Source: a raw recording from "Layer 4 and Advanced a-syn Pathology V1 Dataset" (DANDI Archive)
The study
Alpha-synuclein preformed fibrils, which seed Lewy-like aggregates as in Parkinson's disease, were injected into mouse primary visual cortex (V1). Neuronal calcium was then imaged in living mice, in layer 4 at 3-6 months and, in Thy1-jRGECO1a mice, at an advanced stage from 11 months.

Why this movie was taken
It is one of many runs collected to follow V1 activity, here a spontaneous run (not a grating run) 11 months after injection. The file does not say whether this mouse received fibrils or was a control. Two-photon imaging of jRGECO1a, a red calcium indicator in excitatory neurons that brightens when they fire; it does not label aggregates. Left: fluorescence, fixed contrast. Right: same field, dF/F above each pixel's 30th percentile in this clip, black 0% to white +51%; fine speckle is noise and embossed edges are tissue motion. Imaged at 10 Hz, 4 raw frames averaged per frame (about 0.4 s), 150 frames, 0-59.6 s on the clip's clock; an excerpt (raw frames 1349-1948 of 3000). Frames were rigidly aligned (largest shift 2 px) and smoothed in space and time, so fast events are blurred. Scale not recorded; view may be rotated or mirrored. Not chosen for its content; it may be uneventful.

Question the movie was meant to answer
Without grating stimulation, does calcium fluorescence change in this V1 field, and if so where, when, and how are any changes related between cells?

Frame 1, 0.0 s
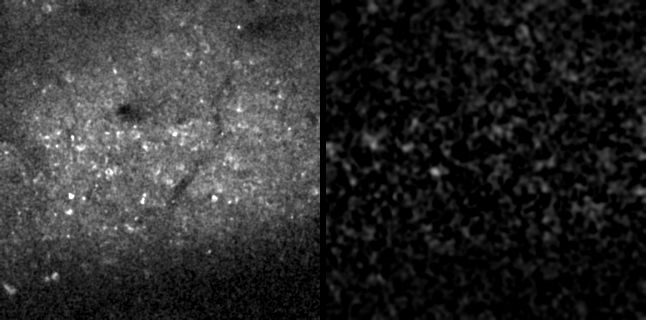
Excitatory neurons of mouse V1 fill this field, carrying jRGECO1a, whose fluorescence rises when spikes open voltage-gated channels and calcium enters the cell. Somata appear as small rings where the indicator is excluded from the nucleus, set in a diffuse glow from the dendrites and axons of the neuropil. The dark pit and the oblique dark streak are probably blood vessels, which hold no indicator. Some of the compact, very bright spots may be indicator accumulated in lysosomes, known for this family of red sensors, so steady brightness should not be read as firing, nor as aggregates, which are unlabelled.

Without gratings, V1 is driven by recurrent cortical input, thalamic input and behavioural state, so cells may fire alone or in shared bouts. In other work, synuclein fibrils seed pathology that can alter such activity, but this animal's treatment is unknown.

At the start the network is mostly quiet: the dF/F map is largely noise-level speckle, with no field-wide rise in the neuropil. One ring-shaped soma left of centre sits modestly above its baseline, as does a patch among the bright spots farther left; these may be weak or fading calcium transients, but a single frame cannot separate them from noise or slight motion.

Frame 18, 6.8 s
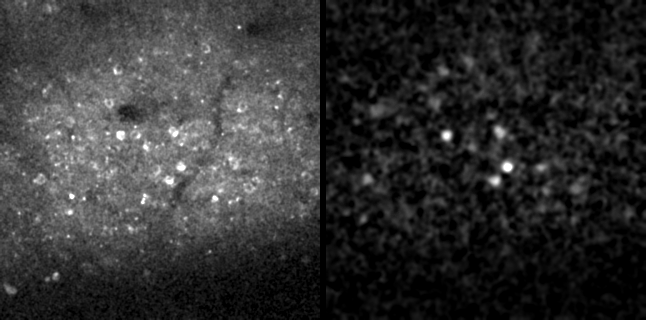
A few excitatory neurons are now firing in separate bouts while most of the field stays near baseline. A soma between the dark pit and the oblique vessel rises from 0.4 s and is brightest at about 0.8 s. A cell just below the pit is high from 1.6 to 2.4 s and much dimmer by 3.2 s, fitting a short burst followed by calcium extrusion. A third soma, left of the lower vessel, is high from 2.8 to 5.6 s, dips at 6.0 s, then brightens again. jRGECO1a fluorescence in V1 halves within about 0.4 s once firing stops (PMC4846379), so a plateau this long probably means sustained or repeated spiking. Its close neighbour peaks at 5.6 s while the third soma is still up, and is fading by 6.8 s.

At 6.8 s all four are raised together, three having just brightened, with a neuropil rise of about 6%. That could reflect shared recurrent or state-related input. Smaller neuropil rises at 1.2 and 3.6 s accompanied only a few active cells, and the cells' earlier peaks were staggered, so one overlap does not establish coupling.

The ring raised at 0.0 s declines step by step over about 1.6 s. That fits the tail of an earlier transient, but the tissue also slides slightly sideways over the same interval, so a change of focus is not excluded.

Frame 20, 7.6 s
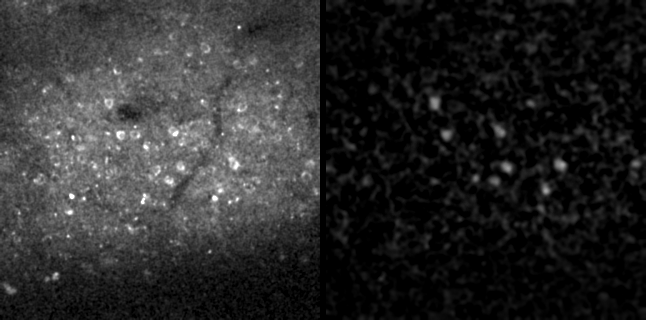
The shared bout is fading while other neurons join late, so activity is staggered rather than synchronous. A soma just left of the dark pit, faintly raised at 6.8 s, peaks at 7.2 s and is dimmer but still up at 7.6 s, as expected if a brief burst admits calcium that is then buffered and extruded. Across the oblique vessel, one soma is already rising at 6.8 s and holds through 7.6 s, while a second starts at 7.2 s and is brightest at 7.6 s. The four earlier cells fall below their 6.8 s level but stay above baseline, and the neuropil glow subsides to near baseline, fitting a weakening of common input.

The vessel looks longer and more continuous from 7.2 s, and different rings are visible, so the imaging plane has probably shifted. That could exaggerate the joint dimming and some late gains, such as the spot at the right edge. The cell beside the pit began to rise before the shift, but most of its gain coincides with it, so it is only somewhat safer than the others. The sequence could reflect a lingering network state or independent bursts; it does not show propagation.

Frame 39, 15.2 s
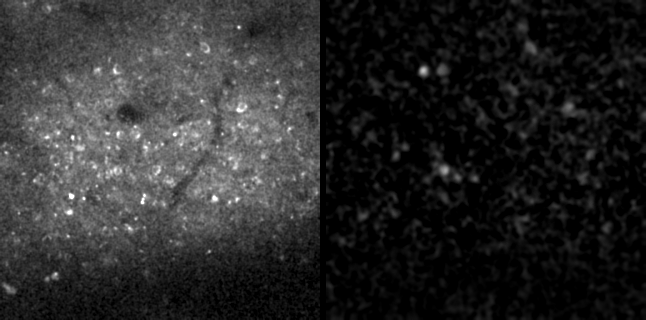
The first bout ends, leaving sparse firing before a largely different group of neurons becomes active. Most somata bright at 7.6 s are near baseline by 8.8 s, and the two clearest remnants left of the oblique vessel are faint. That fits spiking stopping while calcium is buffered and extruded, although the plane shift may exaggerate the speed.

From 8.8 to 14.0 s, only scattered, mostly weak signals appear, including a left-edge spot that stays raised through 11.2 s, and no neuropil rise accompanies them.

By 15.2 s, two neighbouring somata above the dark pit and another well below it brighten, with a weaker rise across the vessel. The upper pair was at most faint at 14.0 s, suggesting a recent burst. Their overlap could reflect shared local input or chance. Several rings have again changed visibility, so renewed axial motion may contribute. The turnover nevertheless argues against one fixed group firing repeatedly, and no spreading order is apparent.

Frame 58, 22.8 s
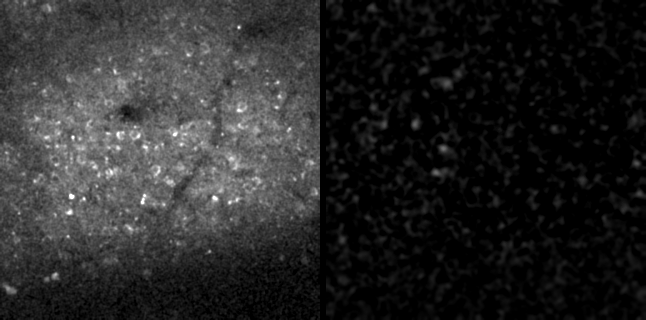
The network keeps firing as a relay of single neurons and small groups rather than entering another shared bout. The trio bright at 15.2 s is near baseline by 16.4 s, when only a cell near the right edge stands out. By 17.6 s one soma just left of the vessel and two across it rise, with a faint neuropil glow that probably reflects local axonal or dendritic activity. By 19.2 s these fade while three others brighten: one at the upper left margin and two left of the dark pit.

The upper left soma is the clearest transient: it brightens sharply from 18.8 s, peaks at 19.2-19.6 s, and has lost more than half of its rise by 20.4 s. In V1 of Thy1-jRGECO1a mice under anaesthesia the indicator's signal halves in under 0.2 s (PMC6181368), so this slower fall probably combines tapering spikes with the smoothing of the clip. A right-edge cell peaks at 20.4 s, and a ring-shaped soma left of the vessel at 21.6 s.

At 22.8 s only weak signals remain. The vessel and several rings have changed again, so axial motion may contribute. Successive active cells lie far apart, arguing against a travelling wave.

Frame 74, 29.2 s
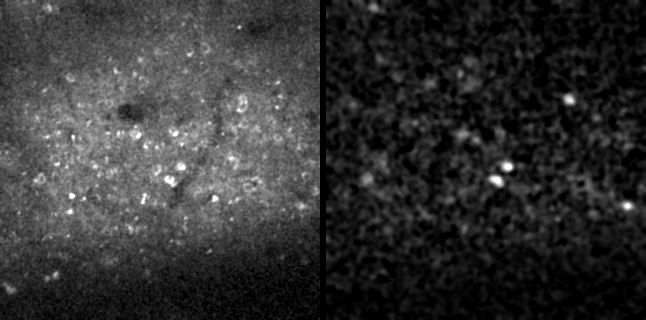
The network fires a small local burst, falls almost silent, then enters a second, broader bout. A soma left of the oblique vessel rises from 23.2 s and is brightest at 24.8 s, beside a weaker close neighbour and a diffuse patch across the vessel. By 26.0 s it has faded, fitting spiking followed by calcium clearance. A scattered set of about seven cells flickers on at 26.4 s without a neuropil rise, and the field is nearly quiet at 28.0 s.

By 29.2 s the same two neighbours flare again, now both strongly, along with one cell across the vessel and one near the right edge. The neuropil rises by about 6% across the field, suggesting shared recurrent or state-related input. These are the same two neighbours that overlapped near 5.6 s, so this is their third joint activation. That hints at common drive or mutual coupling and qualifies the earlier emphasis on turnover: some cells are re-recruited.

The tissue jumps slightly sideways between 28.4 and 29.2 s and the middle of the vessel becomes fainter, so the animal may have moved as the bout began, and axial motion may inflate it. A second ring beside a ring-shaped soma across the vessel is probably the active cell itself, brightening by more than 40%. The pair's earlier rise makes it the safest evidence of firing.

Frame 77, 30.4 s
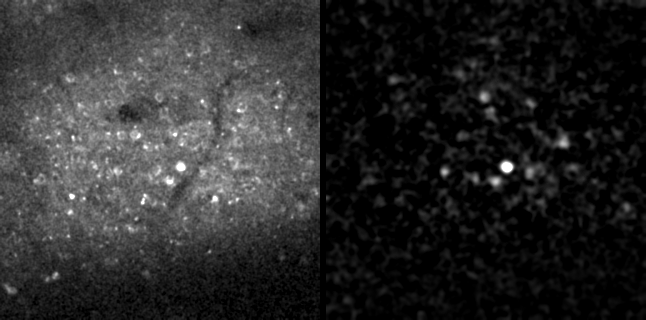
The second bout breaks up as the two co-active neighbours left of the oblique vessel part ways. The lower one is strongest at 29.6-30.0 s, then loses about a quarter of its rise by 30.4 s, while the upper one keeps gaining, probably because continued spiking admits calcium faster than it is cleared. Shared drive may have recruited both, but their different durations argue against tight coupling throughout the bout.

A ring-shaped soma at the far left joins late, flaring at 29.6 s and gone by 30.4 s. The cell across the vessel fades by 30.0 s, and the right-edge cell by 30.4 s. The neuropil glow, fullest around 29.6 s, is almost back to baseline by 30.4 s, fitting withdrawal of common input. Several weaker somata then appear, scattered on both sides of the vessel, with no spreading order.

The tissue shifts again between 29.6 and 30.4 s and the vessel is sharper, so an axial shift may exaggerate the losses. The ring lost across the vessel is probably the active cell there losing its calcium signal, rather than a sign of defocus.

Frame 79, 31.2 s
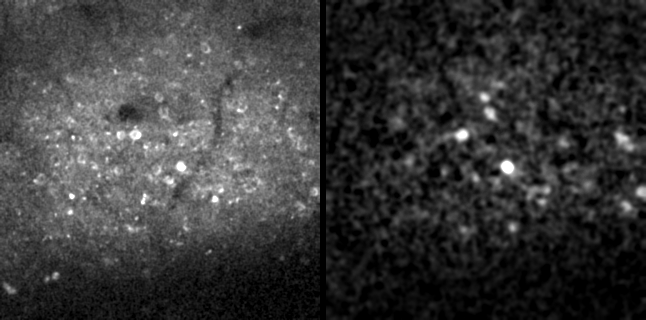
The network re-recruits before the second bout has fully died away, with a new set of neurons joining one persistent cell. The upper cell of the pair left of the vessel still saturates the map, so it probably keeps spiking, while its lower partner sinks toward baseline, further separating their activity. Between the pit and the vessel, one soma peaks at 30.8 s and its neighbour brightens at 31.2 s as the first dims. A soma just below the pit, faint at 30.8 s, flares by 31.2 s, and several right-edge cells rise with it, while the cell across the vessel peaks at 30.8 s and fades.

A neuropil rise of about 8%, up from about 2% at 30.8 s, suggests common input. The middle of the lower vessel has faded, as it had at 29.2 s, so axial motion could contribute to the glow, or movement and arousal could accompany both. In other work, more than a quarter of V1 excitatory neurons respond to locomotion even in darkness (PMC5030095), but no behaviour was recorded in this clip. The cells already rising at 30.8 s are the safer evidence of firing.

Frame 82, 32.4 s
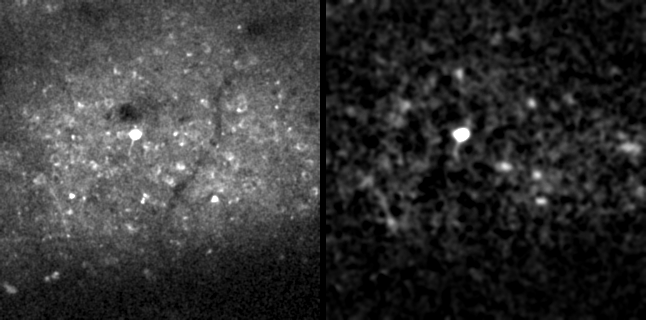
The network reaches its most widespread activity of the clip so far at 31.6 s, then narrows toward one dominant neuron. At that moment about fourteen cells are clearly active, against one to three in quiet stretches, and the neuropil is about 10% above baseline. The soma just below the pit keeps climbing from 31.2 s and stays saturated at 32.4 s while the glow partly subsides to about 6%. It probably fires a sustained burst, admitting calcium faster than it is extruded. A thin process, probably a dendrite, lights up beneath it from 31.6 s and strengthens with the soma, as expected if spikes back-propagate and open calcium channels there.

Other cells turn over sooner: the two between pit and vessel are lost by 32.0 s, two across the vessel flare at 31.6 s, one of them gone by 32.4 s, and the upper cell left of the vessel finally decays, suggesting its long burst is ending.

The plane probably shifts again around 32.0 s, when the middle of the lower vessel reappears. That could hasten some of the fading, but the soma and its process both brighten before it, which supports real firing. A faint streak at lower left at 32.4 s remains ambiguous.

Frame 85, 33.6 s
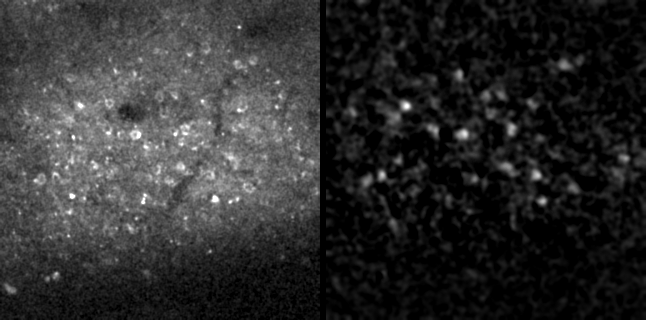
The dominant neuron's long burst appears to end. The soma just below the pit saturates the map through 32.8 s, shrinks slightly at 33.2 s and holds only about half of its plateau by 33.6 s, probably as spiking stops and calcium is buffered and extruded. Its process weakens with it and is only faint from 33.2 s. The soma's dark nucleus is visible again, as expected once cytoplasmic fluorescence falls.

Firing does not stop with it: a soma left of the pit flares at 32.8 s, peaks at 33.2 s and is dimming at 33.6 s, a cell above the pit and another across the vessel are up at 32.8 s, and a far-left cell rises only briefly. This overlap and the cells' different durations suggest separate bursts as the common input withdraws.

The rings across the vessel sharpen at 33.6 s, so an axial shift may speed the dominant cell's apparent decay and explain many weak new spots. Meanwhile the neuropil falls from about 6% above baseline at 32.8 s to about 2% at 33.6 s. Sharper rings therefore come with a weaker glow, which slightly weakens motion as the glow's sole explanation.

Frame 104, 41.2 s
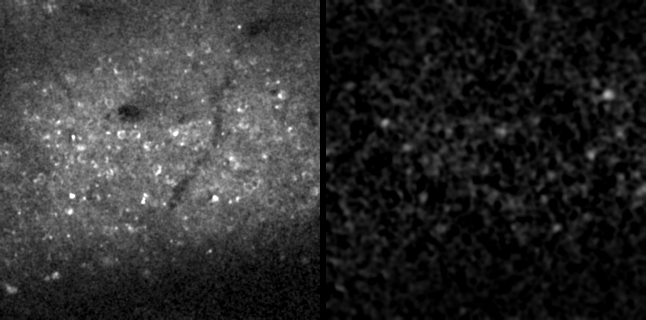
The network settles into sparse, asynchronous firing, with single cells active for about a second and no strong shared bout. The dominant neuron is near baseline by 34.8 s, its burst over, while a different soma just below it flares and is faint by 36.0 s, when the field is nearly silent. Most of the weak spots of 33.6 s are gone by then, consistent with axial motion as a source of some of them.

By 38.8 s a cell right of the pit, also raised at 34.8 s, brightens again with one between pit and vessel, probably from renewed spiking. By 40.0 s a left-side soma, one left of the lower vessel and one at the right edge replace them. Two further cells near the right edge peak at 40.4-40.8 s and are already fading at 41.2 s. The neuropil rises by 4-5% at 36.4-37.6 s and by about 3% at 39.6 s, yet few cells brighten strongly with it, so weak common input does not always recruit a bout. The vessel stays largely continuous from 36.0 s, making these transients safer evidence of firing. A focus across the vessel at 37.6 s coincides with a steadily bright spot, so it is ambiguous. Scattered turnover suggests weak, largely independent drive, without a travelling wave.

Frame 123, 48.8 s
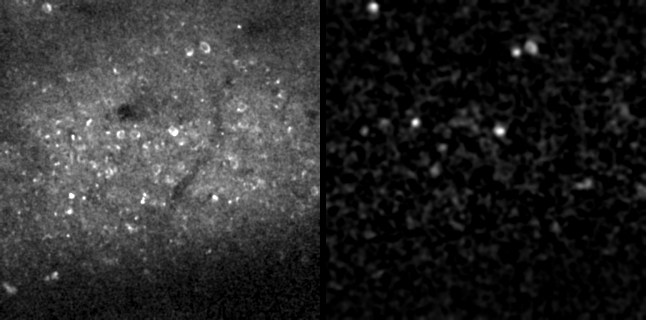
The network leaves its sparse phase and fires in separate clusters, with near silence at 44.8 s. At 42.0-42.4 s an upper-left soma, cells left of the pit and cells across the vessel rise together. One of them is a single ring of a neighbouring pair across the vessel: it brightens by more than 40% with its nucleus still dark while its partner hardly changes, so firing explains this better than a shift of focus. Most fade by 43.6 s, when two cells farther up across the vessel respond instead.

At 46.0-46.4 s a loose bout forms. One of those two cells saturates the map, probably in a strong burst. A soma below the pit and one at the lower right rise by more than 40%, the other upper cell by about 30%, and the neuropil by about 4%, suggesting briefly shared input. The strongest cell is near baseline by about 47.6 s with its ring still visible, so calcium clearance explains this fall better than loss of focus.

From 48.0 s firing is re-recruited in a stagger: a cell left of the pit first, the upper-left soma by 48.4 s, then at 48.8 s a cell between pit and vessel and two adjacent cells near the top. The upper vessel fades just as this top pair appears, making that pair less secure. Neuropil is near baseline here, giving little evidence of widespread drive for this last cluster.

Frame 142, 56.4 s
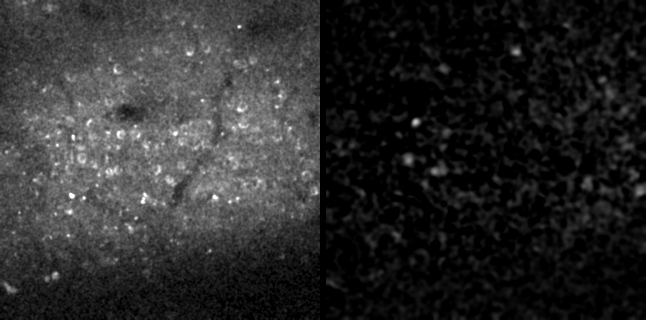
The network passes from clustered activity through one more brief loose bout into sparse firing, punctuated by a strong single-cell burst. The right member of the top pair peaks at 49.2 s and is nearly gone by 50.0 s, while the tissue jumps slightly, so its abrupt loss is partly uncertain. At 50.4 s the left member fires again together with a ring-shaped soma left of the pit, a small cell beside the pit and one near the right edge, and the neuropil rises by about 4%. This overlap suggests shared input, and it has gone by 51.2 s.

From 52.4 to 53.2 s a soma near the right edge saturates the map almost alone. It has lost most of its signal by 54.0 s, fitting a brief burst independent of wider drive, though the vessel's changed continuity leaves some axial contribution possible.

From 54.8 to 55.6 s the small cell left of the pit flares with a weaker neighbour, and it is fading by 56.4 s, when others nearby rise modestly. It was also active at 48.8 and 50.4 s, so it is repeatedly recruited with different partners. The left member of the top pair is raised again at 56.4 s with the upper vessel visible, making it more secure than its neighbour.

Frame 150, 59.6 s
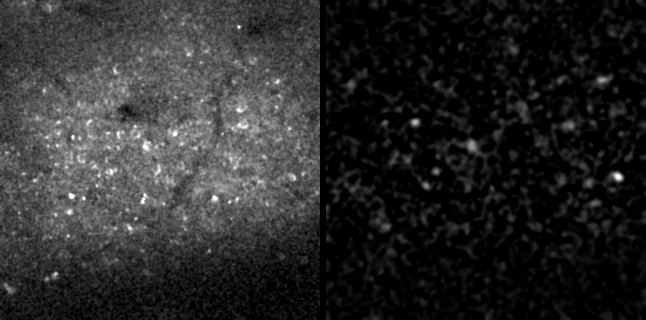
The network gathers into one more broad but staggered bout, then narrows to a few strongly firing cells. At 56.8-57.2 s the left member of the top pair, a ring-shaped soma and a small cell left of the pit, one near the right edge and several more across the vessel rise together, suggesting briefly shared input. The first four are the same cells that fired together at 50.4 s, although the tissue has since moved slightly, so a partly repeated group is more likely here than a repeated motion artefact. Most have faded by 58.0 s, but the ring-shaped soma saturates the map through 58.8 s, probably through sustained spiking. A soma left of the lower vessel starts rising by 58.0 s and peaks at 58.4 s. Both are much dimmer by 59.2 s with rings and vessel still visible, so calcium clearance explains the fall better than lost focus.

The compact right-edge cell that burst alone at 52.8 s is bright again by 57.6 s and stays high at 59.6 s, probably from continued firing. The lower vessel blurs at 59.6 s, making the modest new signal between pit and vessel less secure.

The clip thus shows ongoing activity without gratings: mostly single-cell bursts, occasional loose bouts with partly changing membership, and no consistent spreading order.

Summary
Excitatory V1 neurons fire in brief bursts. Spikes admit calcium, jRGECO1a brightens, and most signals last about a second. The indicator itself decays within a few tenths of a second (PMC4846379), so plateaus of several seconds probably mean sustained or repeated spiking. Four staggered cells overlap in a loose bout at 6.8 s. Sparse firing follows, with small groups at 15.2 s and single-cell relays to 22.8 s. Two neighbours left of the oblique vessel, already co-active near 5.6 s, fire together at 24.4 s and again at 29.2 s in a broader bout, then diverge by 30.4 s. Activity peaks at 31.6 s, with about fourteen active cells and neuropil about 10% above baseline, then narrows to one soma below the pit, which saturates the map through 32.8 s. The network becomes sparse to 41.2 s, forms clusters at 42.0, 46.4 and 48.8 s and a loose bout at 50.4 s, and shows a nearly solitary burst at 52.8 s. In a last loose bout at 56.8 s, four cells from the 50.4 s bout fire together again; one near the right edge is still bright at 59.6 s. Recurrent and state-related input probably shape the bouts; neither was measured.

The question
Partly answered. Calcium fluorescence clearly changes without gratings, in scattered somata on both sides of the vessel. The safest events are single-cell transients with ring or vessel still visible: the soma below the pit (31.2-33.6 s), one across the vessel (45.6-47.6 s) and the ring-shaped soma left of the pit (56.8-59.2 s). Cells are mostly staggered, with loose bouts near 6.8, 29.2-32.4, 46.4, 50.4 and 56.8 s. Membership changes, but many cells are re-recruited and a few fire with the same partners again. No wave or fixed order is apparent. Coupling remains unresolved because tissue motion accompanies several bouts, overlaps are few, and smoothing hides fast timing. The movie cannot attribute anything to fibrils.

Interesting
1. Two neighbours left of the vessel are co-active three times (about 5.6, 24.4 and 29.2 s) but differ in onset or duration, and four scattered cells coincide at both 50.4 and 56.8 s. They may share input without strong coupling. Low to moderate confidence: few events, and the groups were picked after looking. Test pair and group correlations across all 3000 frames against time-shuffled traces, then stimulate one cell optogenetically.

2. The soma below the pit stays bright for about two seconds while a thin process lights beneath it from 31.6 s, strengthening and fading with the soma. This could be sustained spiking with dendritic calcium entry by back-propagation. Moderate confidence in both, because they brighten before the vessel's appearance changes, but the mechanism is a guess. Test with faster volumetric imaging and targeted electrical recording.

3. The largest neuropil rises (29.6 and 31.6 s) accompany small jumps of the tissue, yet a similar jump near 49.2 s is followed by a rise of only about 4%. In another spontaneous run of this mouse, similar rises are only weakly related to sideways tissue motion. Movement or arousal could drive both, and motion alone is a less complete explanation. Low confidence, since axial motion was not measured. Record locomotion and pupil size alongside a calcium-independent structural marker, correct axial motion, and ask whether the rises persist.

